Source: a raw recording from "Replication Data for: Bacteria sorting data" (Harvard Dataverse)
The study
Group A Streptococcus is carried by flow through a deterministic lateral displacement (DLD) device (device 1), a microfluidic pillar array that sorts particles by effective size. The species is non-motile, so movement is passive; whether the bacteria were alive is not recorded.

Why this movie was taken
It is one of several short clips of passages along pillar rows; other files show outlets and an outlet reservoir. The authors cropped it to about two rows, in what is inferred to be the section with the first critical diameter. Flow runs left to right. The large fixed circles are pillars; small moving objects are inferred to be bacteria or clusters. Top: transmitted light (inferred brightfield), no fluorescent marker. Bottom: the same frames, lightly smoothed, with static background and pillar vibration subtracted; mid-grey is no change, dark and bright are optical contrast, and faint pillar outlines are artefacts. 40X according to the file name. All 59 frames are shown; frame interval, duration, scale, strain and flow rate are unknown. No stimulus is recorded. The source is JPEG-compressed and enlarged 2x.

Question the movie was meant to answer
What path does a bacterium or cluster take past the pillars as the flow carries it?

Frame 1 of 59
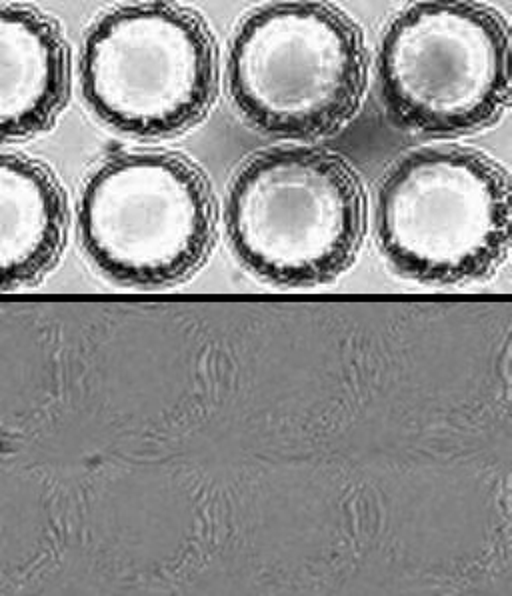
Group A Streptococcus is a non-motile, roughly micrometre-sized coccus that divides in successive parallel planes. Daughter cells that stay joined by their walls form pairs and chains, and surface proteins can also make cells clump, so one strain can present particles of many sizes and shapes. A DLD array turns those differences into different paths. Its rows are usually offset slightly from the flow, and laminar streams divide around every pillar. A particle below the critical size stays in its stream and eventually zigzags between pillars, while a larger one is pushed out of the stream nearest the pillar and is bumped along the row. For a chain, the effective size also depends on how it is oriented and how it tumbles, and the clip probes which path such a particle takes.

At this moment, one small, slightly elongated object, probably a short chain or small cluster, is being carried into the gap between the second pair of pillars. It lies close to the upstream shoulder of the lower pillar, where its stream must squeeze over that pillar or divert below it. It is about a tenth of a pillar wide, but individual cocci are not resolved. A second dark feature in the gap just upstream may be another particle entering. One frame cannot yet distinguish bumping from zigzagging.

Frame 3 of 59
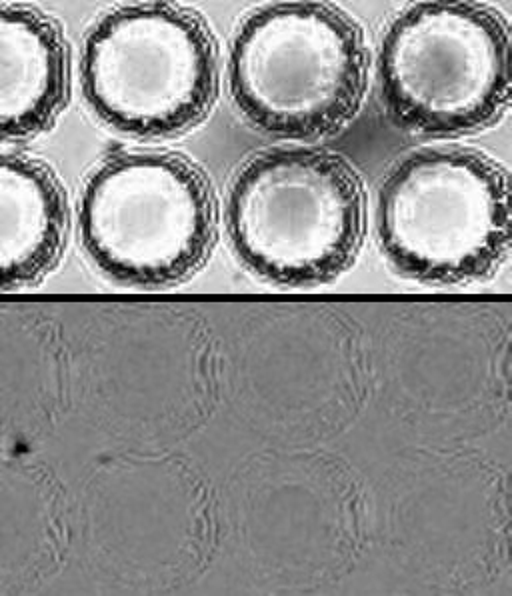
A second, larger particle is now clearly being carried through the narrow gap between the first pair of pillars, confirming the possible entry noted earlier. It advances by roughly its own width across the three frames, and has passed the narrowest point but not yet left the gap. Its compact, lobed outline fits a small clump or folded chain of Group A Streptococcus, though single cocci cannot be resolved.

The smaller particle also creeps downstream, beside the upstream shoulder of the next lower pillar, and shifts about half as far per frame as the newcomer. That difference fits laminar flow, which is fastest mid-gap and drops to zero at pillar surfaces, so a cell beside a wall lags.

The dark spot a little further along that shoulder does not move. It is a separate object, probably material adhering to the pillar, and the smaller particle is approaching it. Neither moving particle has yet passed enough pillars to show bumping or zigzagging.

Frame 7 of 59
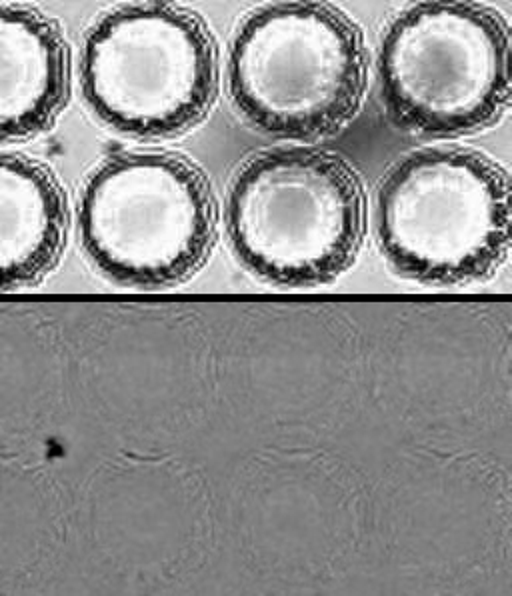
The larger clump is slowing as it leaves the first gap, as continuity predicts: the same flow spreads over a wider cross-section, so the fluid, and the bacteria it carries, lose speed. Its steps shrink from about 40% of its width per frame to about 30%, while its position across the gap hardly changes. Its outline shifts from compact to clearly three-lobed without breaking up. Shear probably turned a firmly joined clump or folded chain of cocci, although a change in focus could also reveal lobes.

The smaller particle seems to climb over the lower pillar's shoulder into the second gap, apparently moving faster as the channel narrows. By the end its trace merges with the pillar's edge artefact, so its exact position is uncertain. The dark spot stays behind on the shoulder, as attached material would.

A much fainter particle is meanwhile sinking through the side opening between the third and fourth upper pillars, toward the clump's lane, at about a sixth of the clump's pace. Such a move between lanes is what a zigzagging particle makes, so part of the flow does turn through these openings. The clump's own encounter with the second pillar still lies ahead.

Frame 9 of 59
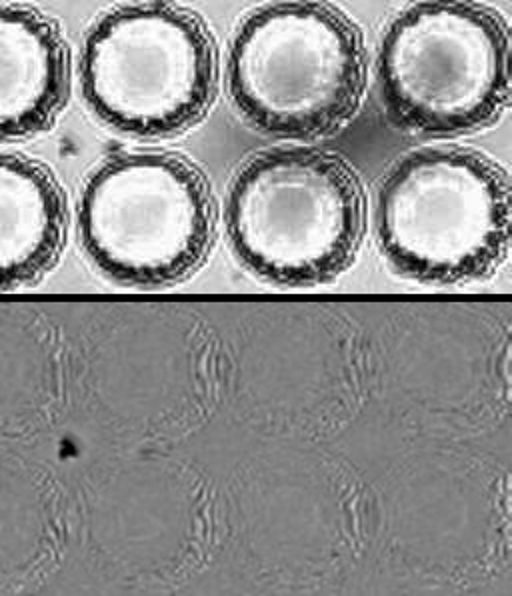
The clump of Group A Streptococcus is now in the widest part of the space between the first and second pillar pairs, where the flow that carries it should be close to its slowest. It advances by just over a quarter of its width per frame, in nearly equal steps, slower than the 40% it covered on leaving the gap, which supports the continuity explanation.

Its path stays almost straight, with no visible drift into the cross-channel between pillar columns. Part of the flow turns there in an offset array, but the clump has not yet reached the next pillar, so this does not establish bumping. The lobes stay together while their arrangement shifts slightly, consistent with slow turning of firmly joined cocci, or with a change in focus.

The smaller particle may be the faint streak moving along the second gap, but pillar residue makes this uncertain. The dark spot on the shoulder remains in place, as attached material would.

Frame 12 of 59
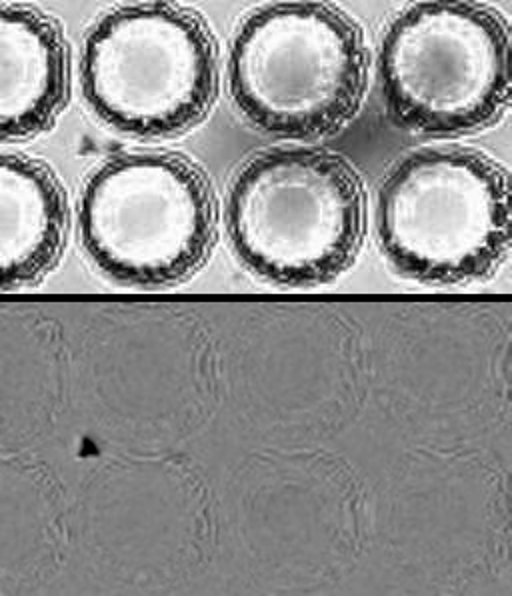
The flow has now carried the clump of Group A Streptococcus across the middle of the space between the pillar pairs to the mouth of the second gap. It still advances just over a quarter of its width per frame in nearly equal steps, so it shows almost no re-acceleration yet. That fits continuity, because the channel's cross-section changes little near its widest point.

The clump has passed the opening of the cross-channel between the pillar columns with almost no sideways drift, so it did not divert below the next lower pillar. This is compatible with bumping, but a zigzagging particle also passes several pillars before switching lanes, so one passage cannot decide.

Its outline changes from separate lobes to a more filled triangle without shedding cells, probably because firmly joined cocci are slowly turning. The attached dark spot lies just ahead and could hinder or deflect the clump. The smaller particle can no longer be followed reliably.

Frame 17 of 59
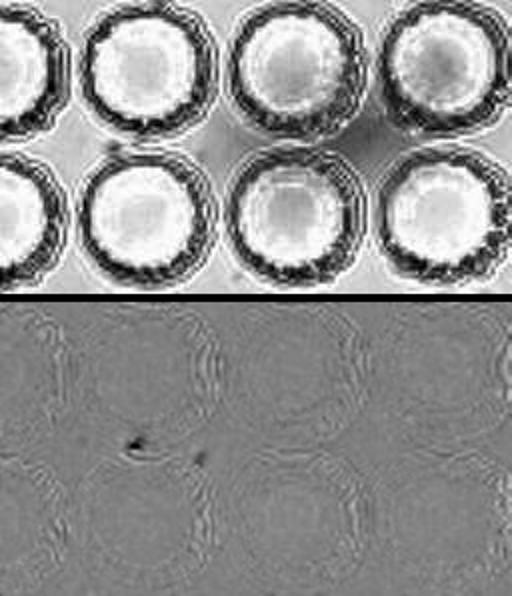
The flow is now squeezing the clump of Group A Streptococcus through the second gap, and it speeds up as continuity predicts: its steps grow from about 30% of its width to nearly half. It passes the attached dark spot without stalling, and the spot stays behind, so the two neither stick together nor dislodge each other. The clump edges slightly away from the lower pillar, toward mid-gap. Steric contact could cause this, as in bumping, but streamlines following the pillar's curve would do the same. Its lobes rearrange, probably by rotation; its apparent shrinkage is unreliable against the pillar edges.

A faint particle, probably the smaller one lost earlier, emerges along the lower pillar's downstream shoulder, slower than the clump, consistent with near-wall or decelerating flow. A very faint smudge creeping behind the clump is probably another, out-of-focus particle.

Two other faint particles show that lanes are being switched nearby. The one between the third and fourth upper pillars sinks to the lower end of that side opening and starts to bend downstream around the fourth upper pillar, into the clump's lane. Another leaves the lane above and enters the first upper side opening.

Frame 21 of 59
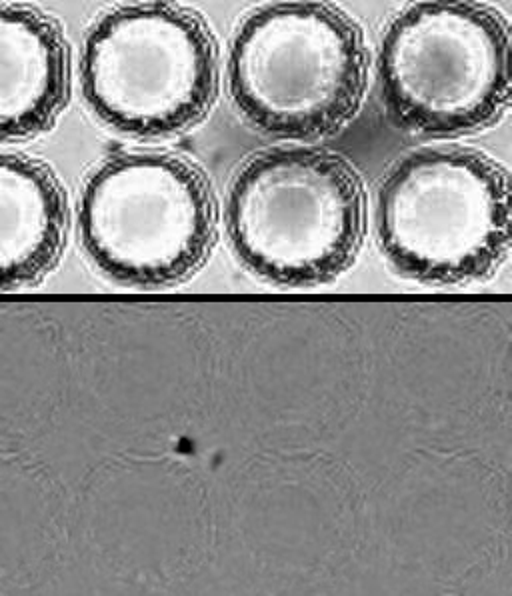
The flow carries the clump of Group A Streptococcus through the narrowest part of the second gap and out past the pillars' downstream shoulder. Its steps reach just over half of its width, then shorten, as expected where the channel begins to widen. It stays close to mid-gap, with no lasting sideways shift, so the earlier slight move away from the lower pillar is weak evidence for bumping. Its layered outline becomes a compact block without visibly shedding cells; rotation of firmly joined cocci could do this, but clearing the pillar edges also makes it easier to see.

The smaller particle slows to roughly a third of the clump's speed, so their separation halves without contact. It is elongated and tilted across the flow, fitting a pair or short chain. It sits on a lower stream and is now level with the middle of the cross-channel, but shows no turn into it.

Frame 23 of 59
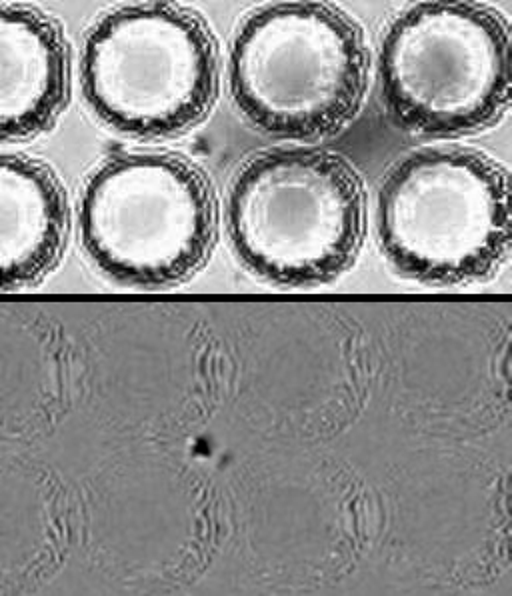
The flow now slows the clump of Group A Streptococcus as it leaves the second gap for the wider space. Its steps fall from just over 40% to about 30% of its width, repeating the slowdown after the first gap and supporting the continuity explanation. Its outline opens from a block into unequal lobes that stay joined, consistent with turning of firmly bound cocci or a change in focus.

The smaller particle keeps a nearly steady pace, about half the clump's, so the clump goes on closing from behind, without visible contact. The smaller one is probably on a slower stream nearer the side opening, or at a different depth. Its long axis seems to lean further toward the flow direction, as shear would turn a pair or short chain, but it is too faint to be sure.

Neither particle moves noticeably sideways, and the smaller one still shows no turn into the cross-channel. By contrast, the faint particle in the first upper side opening keeps moving across the flow, away from the upper lane, at about a tenth of the clump's pace.

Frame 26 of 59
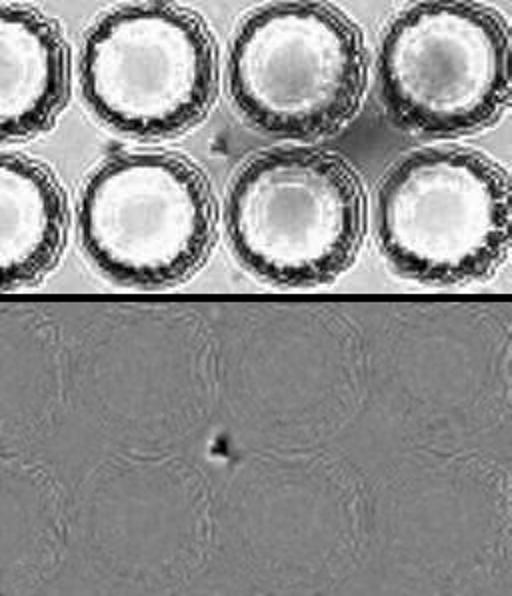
The clump of Group A Streptococcus has now caught up with the smaller particle in the slow, wide space after the second gap. The clump's steps level off at about a quarter of its width per frame, close to its pace in the previous wide space, while the smaller particle covers roughly half to two-thirds of that distance. By the last frame their outlines meet, and the small one looks like a tail on the clump's leading lower side. They may be touching, or only overlapping in projection at different depths. Surface proteins can make these cocci aggregate, but lasting adhesion would require the pair to move at one speed, which is not yet shown.

The smaller particle has also passed the middle of the cross-channel without drifting into it, so a switch below the next lower pillar now looks less likely, though it has not yet passed that pillar's shoulder. The clump's lobes become triangular again, probably through slow turning.

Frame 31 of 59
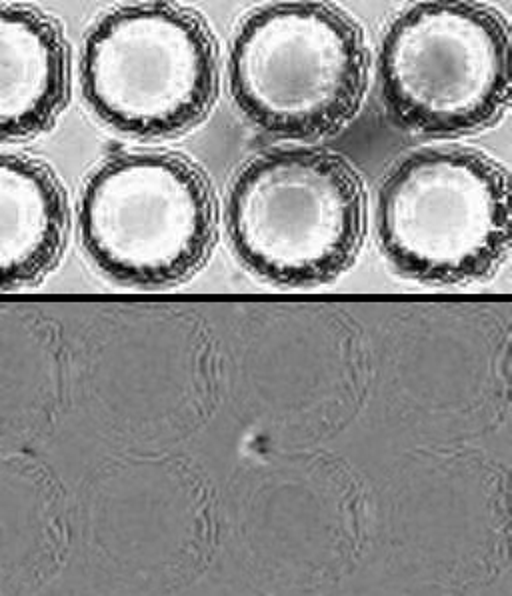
The flow has carried the clump of Group A Streptococcus past the cross-channel to the third pillar pair, over the upstream shoulder of the lower pillar. It covers roughly a quarter to a third of its width per frame, with longer last steps as the gap narrows. It has now passed two side openings without dropping below a lower pillar, which fits bumping but also the straight stretch before a zigzag. The faint particle in the first upper side opening continues the other way, across the flow and away from its old lane.

The smaller particle's tail-like trace folds into the clump's outline. At its earlier pace the clump would only now be drawing level with it, so being hidden there does not show that the two are bound. The clump's dark lobes split into about three while its trailing edge brightens. Rotation may contribute, but in another clip of the same pillars a different cluster also brightens over this stretch, so local optics probably explain much of it.

A new small particle, perhaps a pair or short chain, appears just downstream of the first gap's narrowest point, close to the lower pillar.

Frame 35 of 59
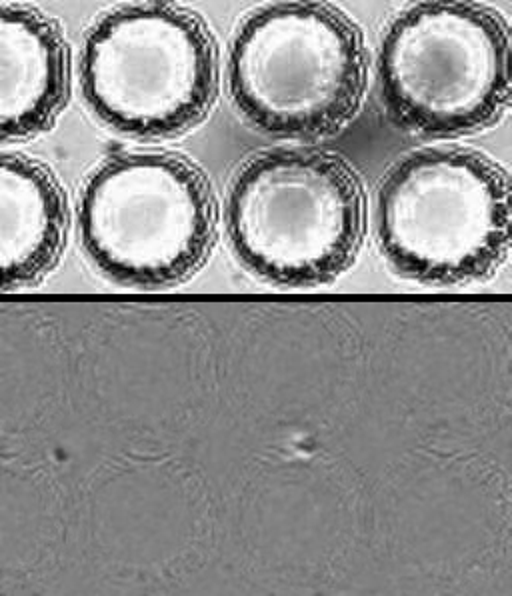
The narrowing third gap speeds up the clump of Group A Streptococcus again. Its steps grow from about 40% to just over half of its width, carrying it just past the narrowest point. This is essentially the same peak pace as in the second gap, so the clump is probably riding the same part of the flow profile from gap to gap.

Its path stays nearly straight, close to mid-gap, still without separating bumping from the straight part of a zigzag. The dark lobes merge into a narrow wedge, then fade between bright flanks. Rotation may contribute, but a different cluster in another clip also turns bright in this gap, so local optics and pillar edges probably dominate. No small particle can be seen apart from the clump; it could still be hidden alongside, so whether they travel together stays open.

The newcomer leaves the first gap at about two-thirds of the clump's speed and slows steadily as the channel widens. It drifts slightly toward the lower pillar's side, as a spreading stream would carry it, and rounds up, perhaps as a pair turning.

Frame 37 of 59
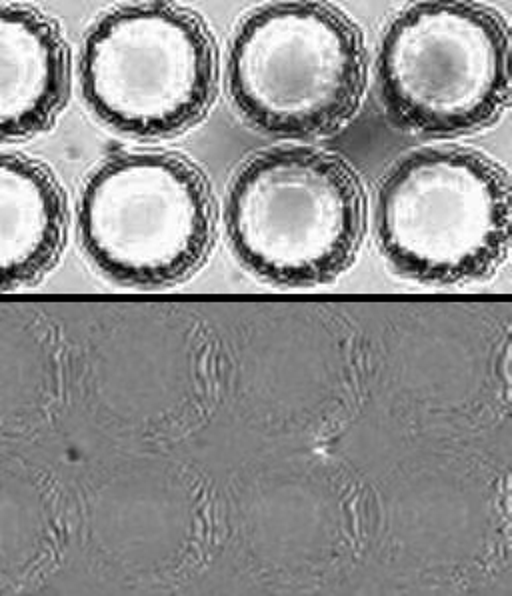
The flow carries the clump of Group A Streptococcus along the downstream shoulders of the third pillar pair, still at close to half its width per frame. Its contrast becomes lopsided: the bright flank nearer the lower pillar intensifies while a dark wedge tilts ahead toward the upper pillar. Firmly joined cocci may have turned in the shear, but pillar edges incompletely removed here, and optics that also brighten other clusters over this stretch, could produce the same pattern. The bright and dark parts move oppositely across the gap, so neither shows that the clump changed stream, and no separate small particle is visible leaving it.

The newcomer reaches the middle of the cross-channel after the first pillar pair at a steady pace, about half the clump's, and holds its position across the flow. The slight drift toward the lower pillar's side has stopped, so it was probably just stream spreading after the gap. It stays compact and shows no turn into the opening, but has yet to pass the next lower pillar.

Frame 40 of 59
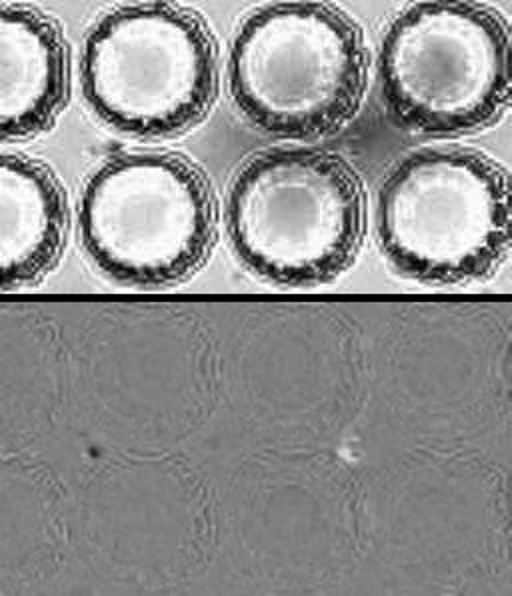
The flow slows the clump of Group A Streptococcus as it leaves the third gap. Its steps shorten from nearly half to about 30% of its width, the third such slowdown. The dark wedge disappears and a bright crescent, open downstream, takes its place. Turning of firmly joined cocci may shape the crescent, but its brightness need not mean a change in depth. A different cluster in another clip of these pillars is also bright across this shaded stretch, so place-dependent optics are the simpler explanation. The clump stays near mid-gap, sheds nothing visible, and is only approaching its third cross-channel.

The newcomer has passed its first cross-channel without dropping into it and now reaches the second lower pillar's upstream shoulder, just short of the attached dark spot. It speeds up slightly, to about the slowing clump's pace, as expected where the channel narrows. It remains dark and compact, probably a pair or short chain. Its course suggests it will pass over this pillar, but it has not yet cleared the shoulder.

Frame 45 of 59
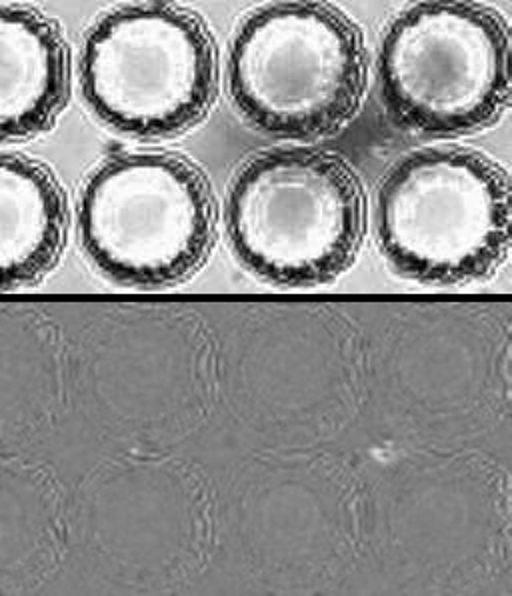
The flow carries the clump of Group A Streptococcus across the slow space before the fourth pillar pair at just over a quarter of its width per frame. It passes its third cross-channel almost straight, reaching the next lower pillar's shoulder. Three openings without a lane change fit bumping, or a long run before a zigzag. Its bright crescent closes around two dark spots, then flattens, as a turning clump might.

A faint dark speck emerges from the clump's trailing edge and falls behind, moving at about half its speed. The smaller particle had the same relative pace and a similar position across the flow in the previous opening. It is therefore probably the same particle, overtaken by the clump without lasting adhesion, though its identity was lost in between. A fainter smudge follows in the second opening, also well below the clump's speed.

The newcomer speeds up into the second gap, apparently passing the attached spot without sticking. It fades among the pillar edges, and a bright dot then appears in the gap, probably the same particle with its contrast reversed by the pillar's halo. In the first upper side opening, the faint lane-switching particle continues across the flow.

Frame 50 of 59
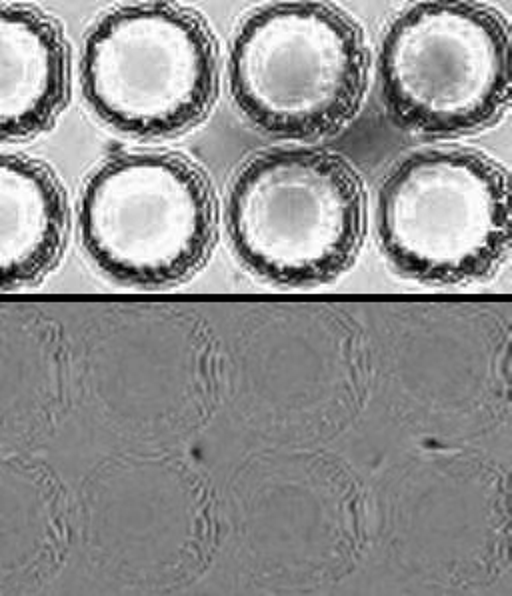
The fourth gap speeds up the clump of Group A Streptococcus again, from about 30% of its width per frame to nearly half, as it passes over the lower pillar without changing lane. Its bright lobes give way to a dark wedge with a bright streak on the lower pillar's side. A different cluster in another clip of the same pillars also goes from bright back toward dark here, so the change belongs largely to the place, not the bacteria; turning may also contribute.

The faint speck keeps advancing at less than half the clump's speed and falls further behind, now just past the middle of the side opening. Its separate, slower track confirms a distinct particle, probably the earlier smaller one, with no turn into the opening yet.

The newcomer clears the second gap quickly, reappears dark, then slows on the downstream shoulder and drifts slightly toward the lower pillar's side. It tilts, then stands across the flow, as a tumbling pair or short chain might. In the lane above, a faint bright particle that has already passed two side openings is slowing beside the third upper pillar.

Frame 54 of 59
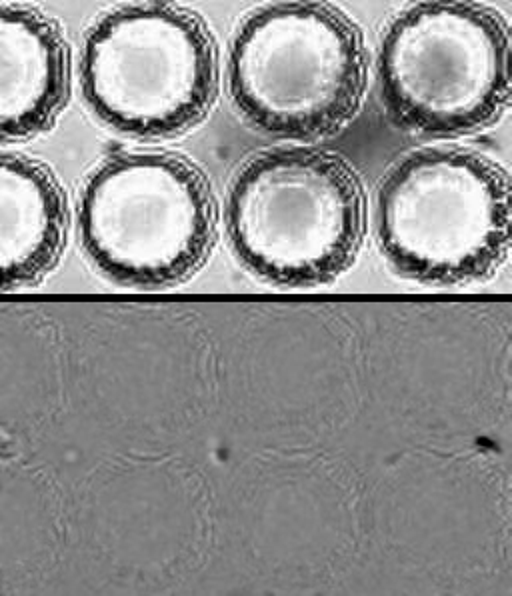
The flow is carrying the clump of Group A Streptococcus out of the fourth gap, and it slows as the channel widens, its steps shrinking markedly. It stays in its lane. Its dark wedge with a bright streak becomes a compact, almost wholly dark body with one end tilted toward the lower pillar's side. Turning may contribute, but leaving the zone where particles look bright, and clearing the pillar's optical edge, probably explain much of it.

The faint speck has crossed the side opening, and its elongated trace shifts slightly toward mid-gap along the fourth lower pillar's upstream shoulder. That suggests it will pass over the pillar, so this small particle does not yet separate from the clump's lane. The faint particle in the lane above behaves differently: after running straight past two openings it bends toward the third one, moving across the flow nearly as fast as along it, as at the start of a zigzag step.

The newcomer moves steadily to the middle of its second cross-channel without turning in. Behind it, a faint bright dot has left the first gap and reached the middle of its first side opening at a similar pace, probably a small cell group out of focus.

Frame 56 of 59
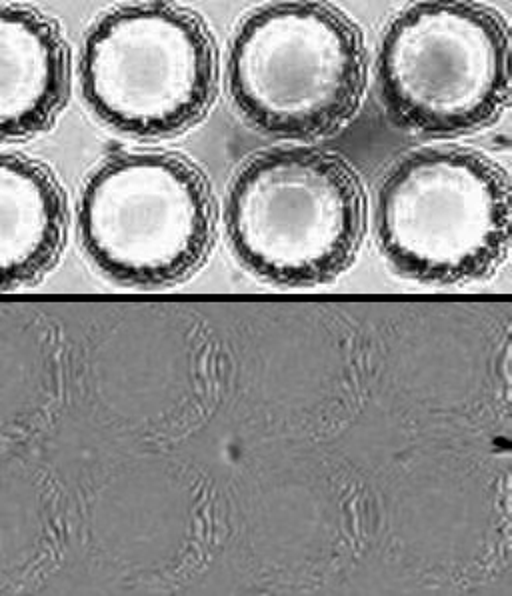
The flow now carries the clump of Group A Streptococcus to the edge of the view, past the fourth pillar pair, at well under half of its width per frame as far as its cropped outline allows. It has stayed in its lane past three side openings, but it is leaving before a fourth can be tested, so bumping remains compatible rather than proven. Its trailing end becomes forked while the parts stay joined, as firmly linked cocci turning in shear might appear.

The newcomer passes the middle of its second cross-channel and edges slightly toward mid-gap, at roughly two-thirds of the clump's speed. This continues the straight course without a turn into the opening. The faint speck creeps along the fourth lower pillar's shoulder, also toward mid-gap, but fades among the pillar edges. The faint particle in the lane above moves further into the third upper opening.

The bright dot passes its first side opening without turning. It moves faster than the newcomer, at least partly because it is already nearing the narrower approach to the second gap while the newcomer is still in a wide space.

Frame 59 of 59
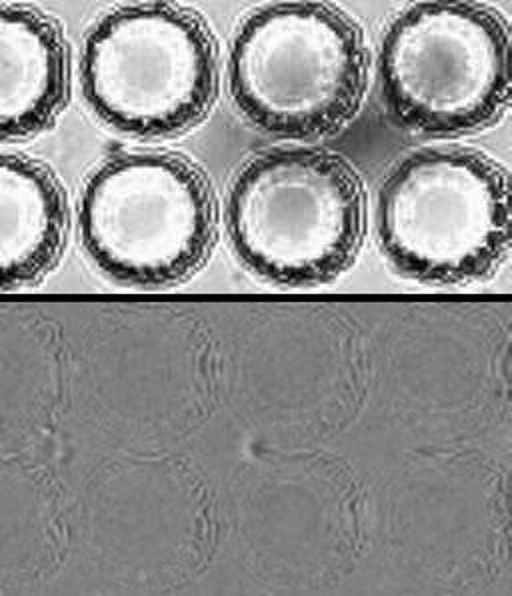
The flow carries the clump of Group A Streptococcus out of view, still in its lane. Its trailing end stays forked and sheds nothing visible, so the cocci are probably firmly joined. It crossed three side openings along a nearly straight path, compatible with bumping, although a zigzagging particle can also run straight between lane changes.

The newcomer has passed its second opening and reaches the third lower pillar's upstream shoulder, speeding up as its channel narrows. Its trailing flank brightens where the clump's did, so local optics probably contribute more than turning or depth. The faint speck's trace thins out along the fourth lower pillar's edge, still heading over it. The bright dot quickens toward the second gap and fades there. Mixed contrast in the first gap may be another out-of-focus particle.

Two fainter particles do leave their lane. The one in the first upper side opening has sunk to about the level of the pillar centres, roughly halfway across, and the one that ran past two openings is turning into the third. Small particles therefore switch lanes here while the large clump does not. That is what sorting by effective size predicts, but with so few particles, of unconfirmed identity, it is suggestive rather than proof.

